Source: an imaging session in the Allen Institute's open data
# A motor cortex neuron that fires after near misses is put in charge of the reward

One neuron in this mouse's motor cortex fired when water almost arrived. If a moving spout came close to the mouth and then came no further, the cell often became active for several seconds. At first this had no consequence, because other neurons controlled the spout. Then the experimenter handed control to this cell. Its response to one failed trial now spilled into the next and pulled the spout in: after six of eight near misses, the next trial succeeded within 2.4 seconds.

That looks like a mouse correcting its mistakes, but it probably needed no learning. The response was already there, and performance fell over the following half hour. The session shows what the upper layers of motor cortex bring to a brain–computer interface before any improvement: cells that react to the approaching spout, cells that fall silent as it comes, and cells whose activity depends on how the last attempt ended.

## The circuit and the task

Layer 2/3 of motor cortex combines sensory input with signals from the thalamus and other cortical areas, and passes the result to the output neurons of layer 5. An interface can give one of its cells a direct effect on the world. In the published version of the task used here, mice raised the activity of a chosen neuron within tens of trials, while most of its neighbours changed little (Daie and colleagues, 2026, preprint). There the threshold sat at the cell's median brightness; here it was well above rest.

Forty neurons were followed for 59 minutes, 125 micrometres deep in the primary motor cortex of a four-month-old female mouse. She expressed the red calcium indicator jRGECO1a under the Thy1 promoter, and had also been injected to label noradrenergic axons. The records do not say which label was read out, but the traces behave like separate cortical cells, most likely excitatory pyramidal neurons, and say nothing direct about noradrenaline. Activity is given as the percentage by which fluorescence exceeded a cell's resting level, and differences as percentage points.

The mouse sat head-fixed in a tube. Each trial began with a tone and the spout out of reach. Whenever the target neuron's brightness passed a fixed threshold, the spout could step about 0.7 mm closer. Nine steps within ten seconds, followed by a lick, earned water. No tone marked a time-out: the spout simply stopped, and withdrew 1.3 seconds later. The experimenter tried four targets in turn. The first three yielded 3 rewards in 30 trials, 1 in 39 and 9 in 61. The fourth, the near-miss neuron, was kept for 33 minutes and yielded 47 in 187.

The mouse collected every reward on offer, typically 0.2 seconds after the spout arrived. Apart from tongue contacts, no record of her movements is available, and her earlier training is unknown.

## One group rises with the spout while other cells fall silent

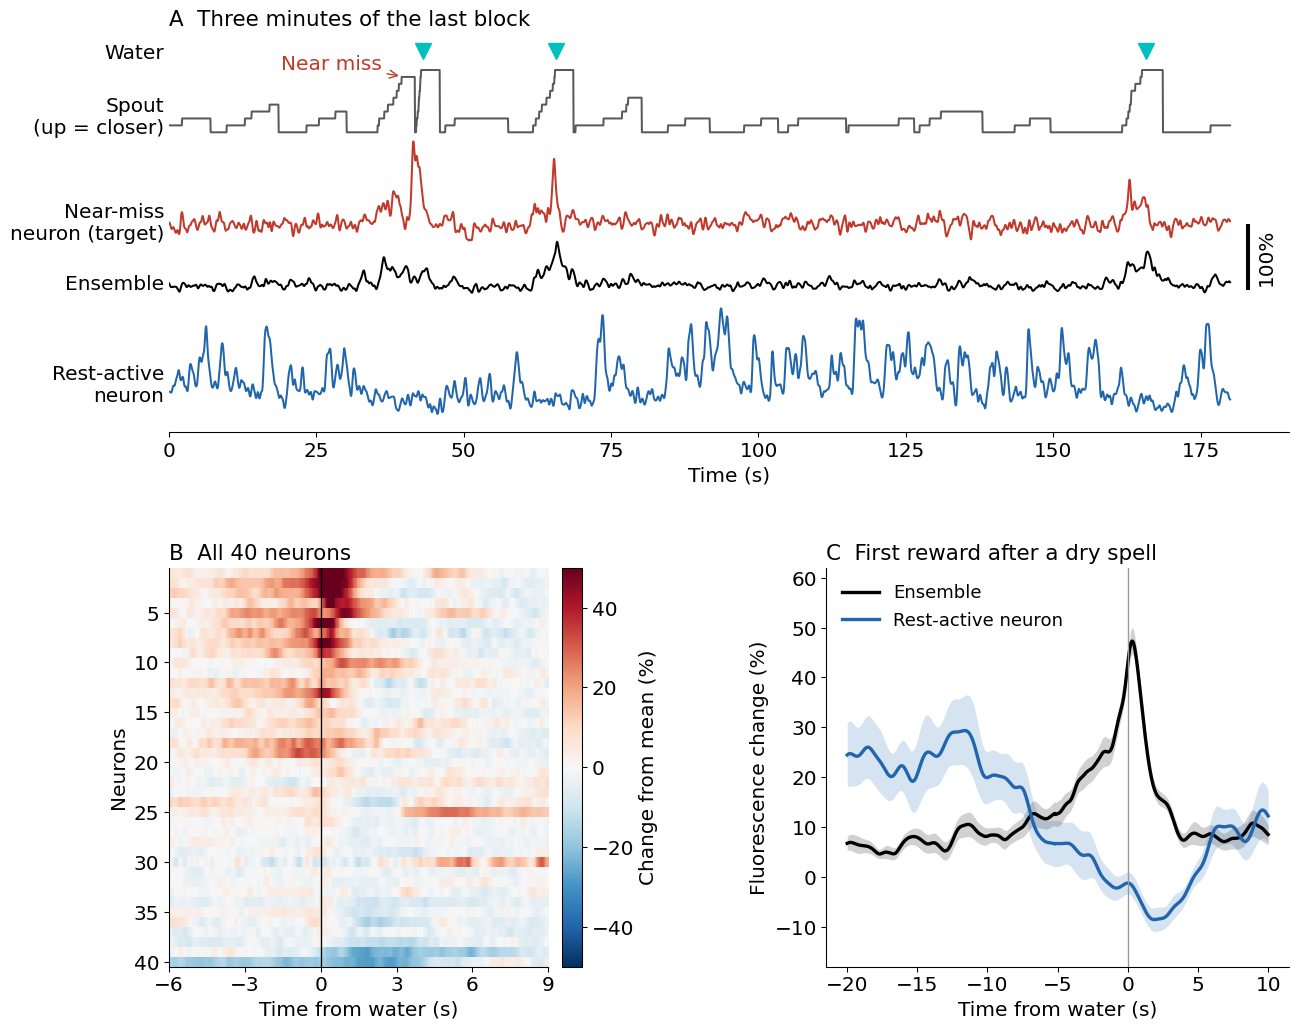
*A: Spout position and activity; the first reward follows directly on a near miss. B: Average activity around water, with neurons ordered on one half of the rewards and shown for the other half. C: The 24 rewards that came more than 30 seconds after the previous one. Shading in all figures is the standard error.*

Twenty of the 40 neurons rose by more than ten points around the time of water, and I call them the ensemble. All four targets belonged to it. The other sixteen members, whose average stands for the ensemble below, built up over several seconds and peaked at 47% about 0.4 seconds after the rewarded lick, against a session average of 9%. The cells appear to have been sorted before the task, so the even split says little about how common such neurons are.

The ensemble did not need water. It produced 166 bursts, and although 58 of the 60 rewards came with one, the other 108 bursts went unrewarded. Away from rewards its members still fluctuated together, with an average pairwise correlation of 0.29, compared with 0.07 among the remaining cells.

Those remaining cells mostly dimmed during drinking. Sixteen fell below their average, and nine were also lower than in the pause after a failed trial. The clearest, which I call the rest-active neuron, fired repeatedly through the long stretches when the spout hardly moved. Before the first reward after a dry spell it dropped from 24% (10 to 20 seconds ahead) to 5% (2 to 5 seconds ahead). It sank to 9% below its resting level during drinking and was halfway back about five seconds after the water.

Movement of the brain is an unlikely cause. The tissue shifted by only about a micrometre at reward. The ensemble reached 38% at rewarded moments with little displacement, but only 15% during larger displacements away from reward.

The circuit probably alternates between waiting and acting. In layer 5 of motor cortex, movement is known to excite some neurons and quiet others, the latter because the large voltage fluctuations of rest disappear (Schiemann and colleagues, 2015). The same could hold here, or the ensemble could suppress its neighbours through inhibitory cells. Neither mechanism was measured.

## The spout drives the ensemble

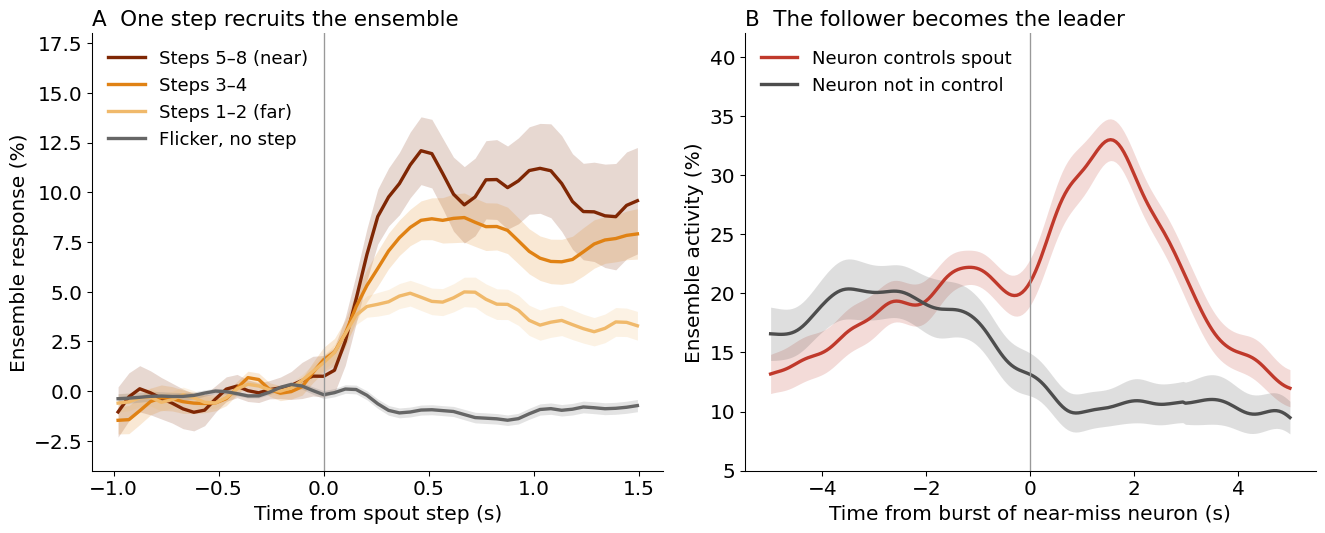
*A: Ensemble response to isolated spout steps made while the target was quiet. B: Ensemble activity around bursts of the near-miss neuron, before and after it took control.*

In a closed loop it is hard to tell whether cortex is moving the spout or responding to it. A flaw in this session separates the two. The target's measured brightness flickered by about 20% from frame to frame, enough to cross the threshold now and then. Of 1,196 steps, 62% came without a clear calcium transient in the target. From the mouse's point of view, the spout often moved by itself.

The ensemble answered 485 isolated steps of this kind within about 0.2 seconds, and it answered more strongly as the spout came closer. It rose by 4.7 points after the first or second step, 7.7 after the third or fourth, and 9.8 after the fifth to eighth. Similar flickers in the same cells, in blocks when they did not control the spout, were followed by no rise (−0.8 points over 1,050 events). The graded response remained when no lick touched the spout within two seconds. It belonged to the last two blocks, which supplied most of the steps; in the first two, even distant steps drew about 13 points.

Some of the build-up before reward is therefore a reaction to the spout. In the published apparatus a pole on the spout touches the whiskers, so touch is a plausible route. The sound of the motor, or a small movement made in reply to each step, would fit as well. The growth with proximity could reflect firmer contact or a mouse increasingly ready to lick.

The loop also rearranged the order in which cells fired. The near-miss neuron moved in time with the ensemble in the first two blocks, and trailed it by about 2.5 seconds in the third, when near misses were common. Once in control, it led by about 0.9 seconds. Across its 47 bursts in the earlier blocks the ensemble was winding down, from 18% before to 10% after. Across its 43 bursts in control the ensemble climbed from 21% to 31%, most steeply on the half or so that ended in water.

This could be mistaken for a newly strengthened connection. However, the third target also led the ensemble, by 0.7 seconds, in its own block and lost that lead in the next. The first two targets, which earned only four rewards between them, showed no clear lead. The simplest explanation is that the connection runs outside the head: the target moves the spout, and the spout and the drink it brings excite the ensemble.

## A neuron for the attempt that failed

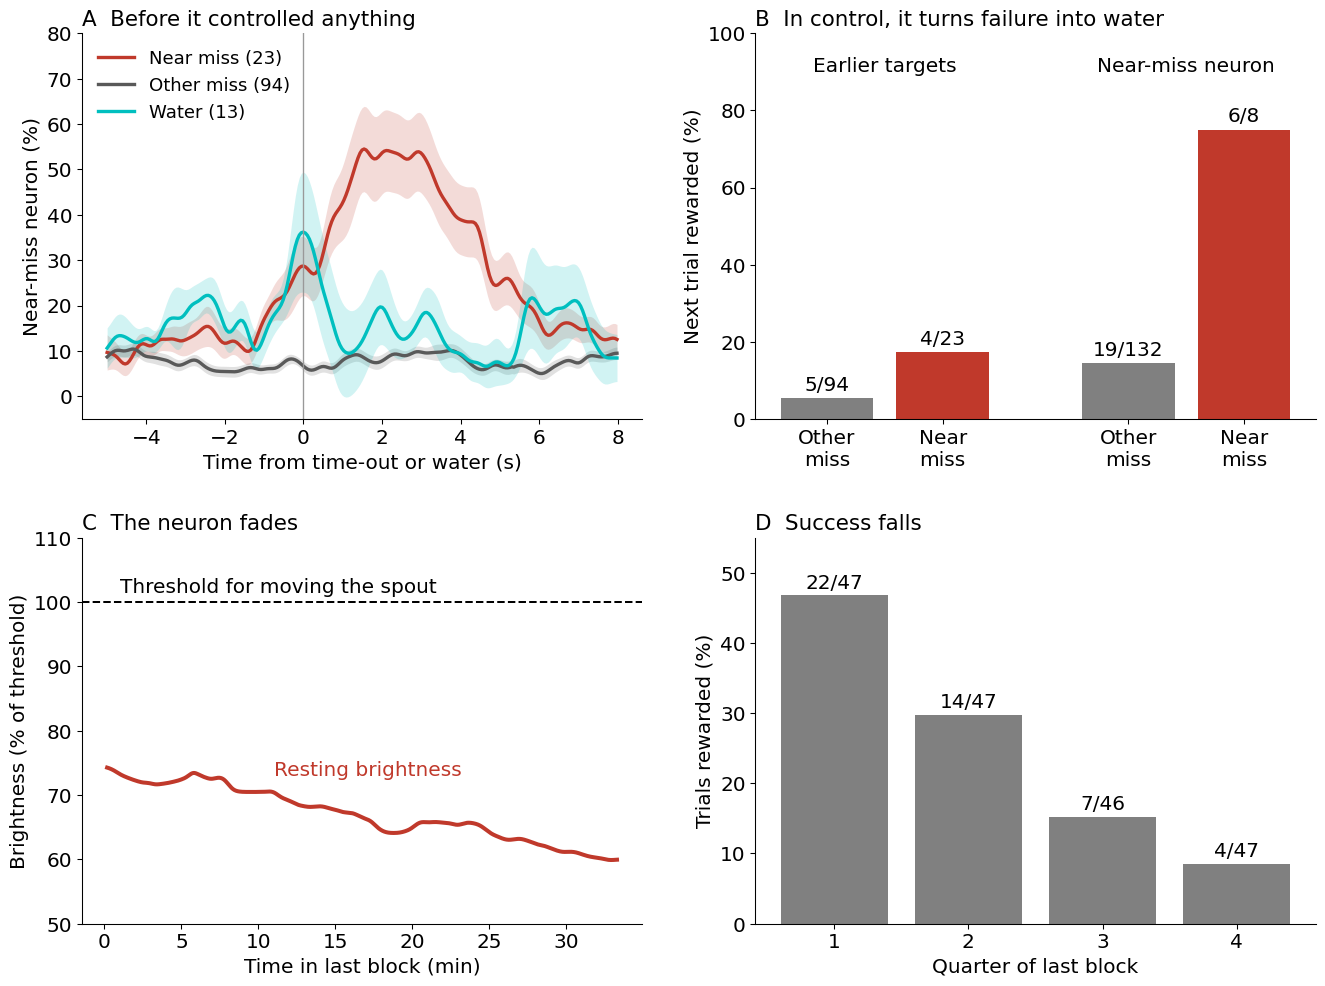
*A: The near-miss neuron during the first three blocks, with numbers of trials. B: Success on the trial after a miss, according to which neuron held control. C and D: Resting brightness of the target and success over the last block.*

Call a trial a near miss if the spout made six to eight of its nine steps. There were 23 of these in the first three blocks, when the future fourth target had no influence on the spout. Between 0.5 and 3.5 seconds after time ran out, its activity averaged 50%. After the 94 other misses it averaged 9%, and after the 13 rewards little more. The difference between the two kinds of miss was the largest among the 40 neurons and survives allowance for having searched them all (p < 0.001). One other cell, the second target, showed a weaker version, 33% against 7%.

The neuron was not simply reporting a nearby spout. It began to rise just as much when the spout arrived with water, but subsided during drinking, when the spout was nearest. Single steps barely moved it, by about two points or less. Nor did it report failure as such, since most failures left it quiet. It responded clearly on 13 of the 23 near misses, and the tongue seemed to matter. Its activity averaged 61% on the 16 near misses in which the mouse touched the dry spout, and 24% on the seven in which she did not. The response was under way before the spout withdrew, and it lasted several seconds into the next trial.

Layer 2/3 of mouse motor cortex is known to contain neurons that report the success or failure of a reach (Levy and colleagues, 2020). This cell may be a relative, signalling a lick that brought nothing. It could equally accompany an effort that water normally cuts short, such as straining towards the spout. Without video, a signal of disappointment cannot be separated from the movements of a disappointed mouse.

## In control, the same response turned failure into water

Only about 1.5 seconds separated the end of a failed trial from the next tone, so the near-miss response outlasted the gap. When the neuron became the target, that timing began to pay. Six of eight near misses were followed by a rewarded trial, compared with 19 of 132 other misses (p = 0.003, allowing for time in the block). In those six trials the spout completed its journey in 0.8 to 2.4 seconds, and in four of them the neuron was already above 50% before the spout withdrew. Successes after other misses took a median of 7.0 seconds.

An alert mouse might simply do better after coming close, and there is a hint of that with the earlier targets: 4 of 23 near misses were followed by success, against 5 of 94 other misses. But those four successes were slow, taking 5.4 to 10 seconds. The rapid recovery appeared only when the near-miss neuron held the spout.

Near misses were not the only route to a quick reward. Of the block's 18 successes within 2.4 seconds, three followed five-step misses and nine followed rewards, often with the neuron active again before the tone. All 18 thus came after a trial in which the spout had travelled more than halfway.

The near-miss response itself had hardly changed. In the pause before the spout withdrew it averaged 36% before the handover and 39% afterwards. An existing response had acquired a new consequence. This accounts for only six of the block's 47 rewards and rests on eight occasions, but it suggests how the choice of neuron can shape an animal's apparent strategy.

## The target faded, and the loop ran down

Nothing in the last block suggests that the mouse learned to drive the neuron harder. Success fell across its four quarters from 47% to 30%, 15% and 9%. The cell produced 2.4 bursts a minute in the block before it took control, 1.8 in its first quarter in control and 0.7 in its last. Ensemble bursts thinned in parallel, from 3.5 to 1.2 a minute.

Meanwhile the task grew harder. All 40 neurons dimmed, by a median of 15%, probably because the indicator bleached. The target lost 19% of its resting brightness while its threshold stayed fixed. At the start it had to brighten by 35% to move the spout, and at the end by 67%. Failed trials averaged 3.2 steps in the first quarter and 1.0 in the last.

Adding the lost brightness back to the recorded signal restores an estimated three to four steps per failed trial in the last quarter, so fading is enough to explain the missing steps. It would not by itself have restored the early success rate: on a generous estimate, only six of those 43 failed trials would have reached nine steps. The large bursts were missing too.

My guess is that the two losses were linked. Chance steps brought the spout closer, a closer spout roused the ensemble and the mouse, and her efforts recruited the target. As the cell dimmed, that sequence started less often. Fatigue or waning thirst could also have contributed, although she still took every reward promptly.

## The tone reached other cells than the targets

Ten neurons responded to the start of a trial with a brief rise, and the rest-active neuron dipped. The strongest responder gained 19 points within half a second. It responded just as well on the 54 occasions when the spout had never left its starting place and so had no distance to withdraw, which points to the sound as the trigger. None of the four targets gained more than about two points. The start signal thus reached this patch of cortex but gave the cells that controlled the spout almost no push.

The state of the ensemble before the tone was more informative. In the last block, leaving aside trials that followed a reward or a near miss, it averaged 12% in the three seconds before 19 successes and 4% before 112 failures. The difference held after allowing for time in the session and for the target's own activity (p = 0.02). However, it roughly halved and became uncertain (p = 0.08) without the nine trials that followed five-step misses. Success may have grown out of bouts of arousal or movement already under way, some of them started by the previous approach of the spout.

## A spout that came too close changed the aftermath of reward

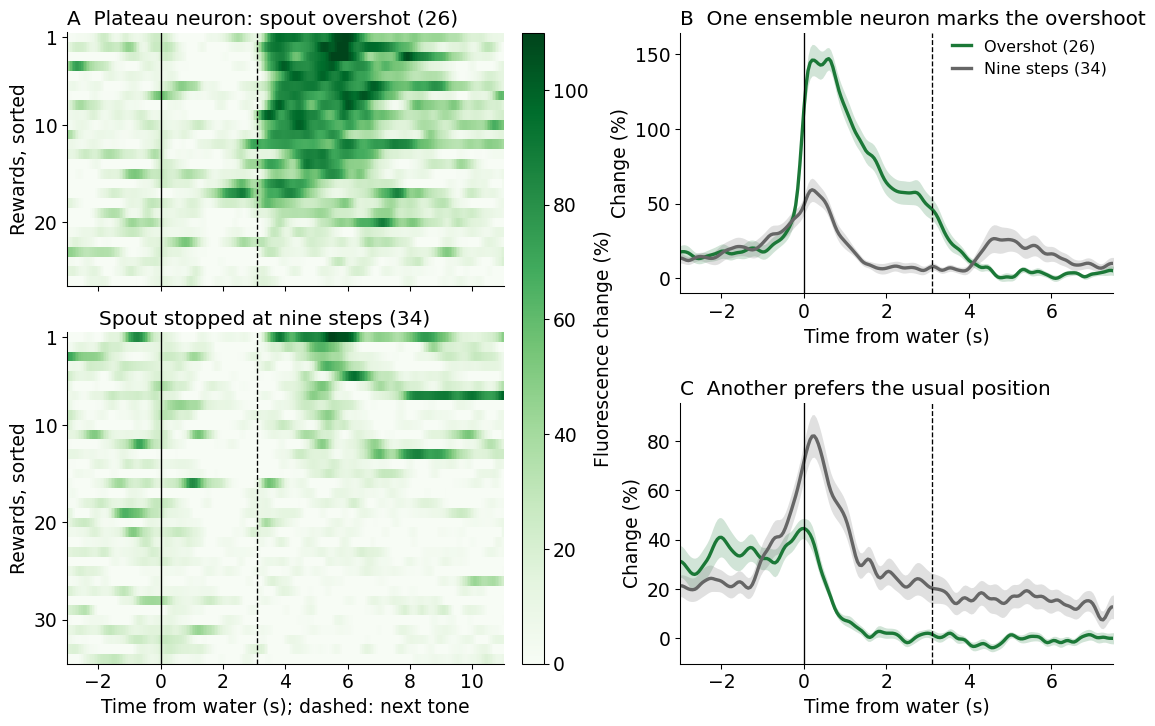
*A: One neuron's activity around each of the 60 rewards, split by whether the spout travelled beyond its ninth step. B and C: Two ensemble neurons, chosen as strong examples, with rewards split in the same way.*

One neuron outside the ensemble was quiet during drinking and then did something close to all-or-none. After 18 of the 60 rewards it jumped to a plateau averaging 79%. After the other 42 it averaged 10%. The plateau began about 0.2 seconds after the next tone, just after the spout withdrew, and lasted about 3.3 seconds. It appeared in all four blocks, and a second neuron tended to rise with it.

The tone and withdrawal were not enough. The plateau followed only 2 of 257 failed trials, and none of the 31 near misses, in which the spout retreated almost as far.

What mattered was where the spout had stopped. Until the mouse licked, the target could push it past the ninth step, by up to 0.8 mm. The plateau followed 17 of the 26 rewards with such an overshoot and only 1 of the other 34 (p < 0.001). Overshoots came with stronger bursts of the target and later licks, but the link held after allowing for both.

The ensemble registered the difference three seconds before the plateau. One member averaged 114% in the two seconds after water when the spout had overshot and 29% when it had not, and its rise was timed to the tongue's contact rather than to the extra step. Another, the second target, showed the reverse, 14% against 50%. Among the overshoots, neither cell distinguished those that led to a plateau from those that did not.

Less than a millimetre of spout position thus changed which neurons accompanied a drink. In the published apparatus the end of the spout's travel is at the mouth, so an overshooting spout probably pressed on the lips or called for a different lick. The plateau might then accompany a wipe of the face once the spout had gone. That is a guess, but it fits a hint that she was otherwise occupied afterwards: in the last block the next trial succeeded after 2 of 11 plateaus and after 20 of the 36 other rewards.

## What this session adds

These are observations of 40 selected cells in one mouse, and the near-miss, rest-active and plateau neurons are single examples, picked out after the fact. The signals also include light from surrounding fibres, which may contribute to small shared responses but cannot readily produce large, opposite patterns in different cells.

Within those limits, neurons in one patch of upper motor cortex divided a simple episode finely, into waiting, approach, a fruitless attempt, an ordinary drink and a drink from a spout that had come too close. Connecting one of them to the spout changed which cell seemed to lead the circuit and what happened after a failure. Both changes can be explained by responses the cells already had, without any new synapse.

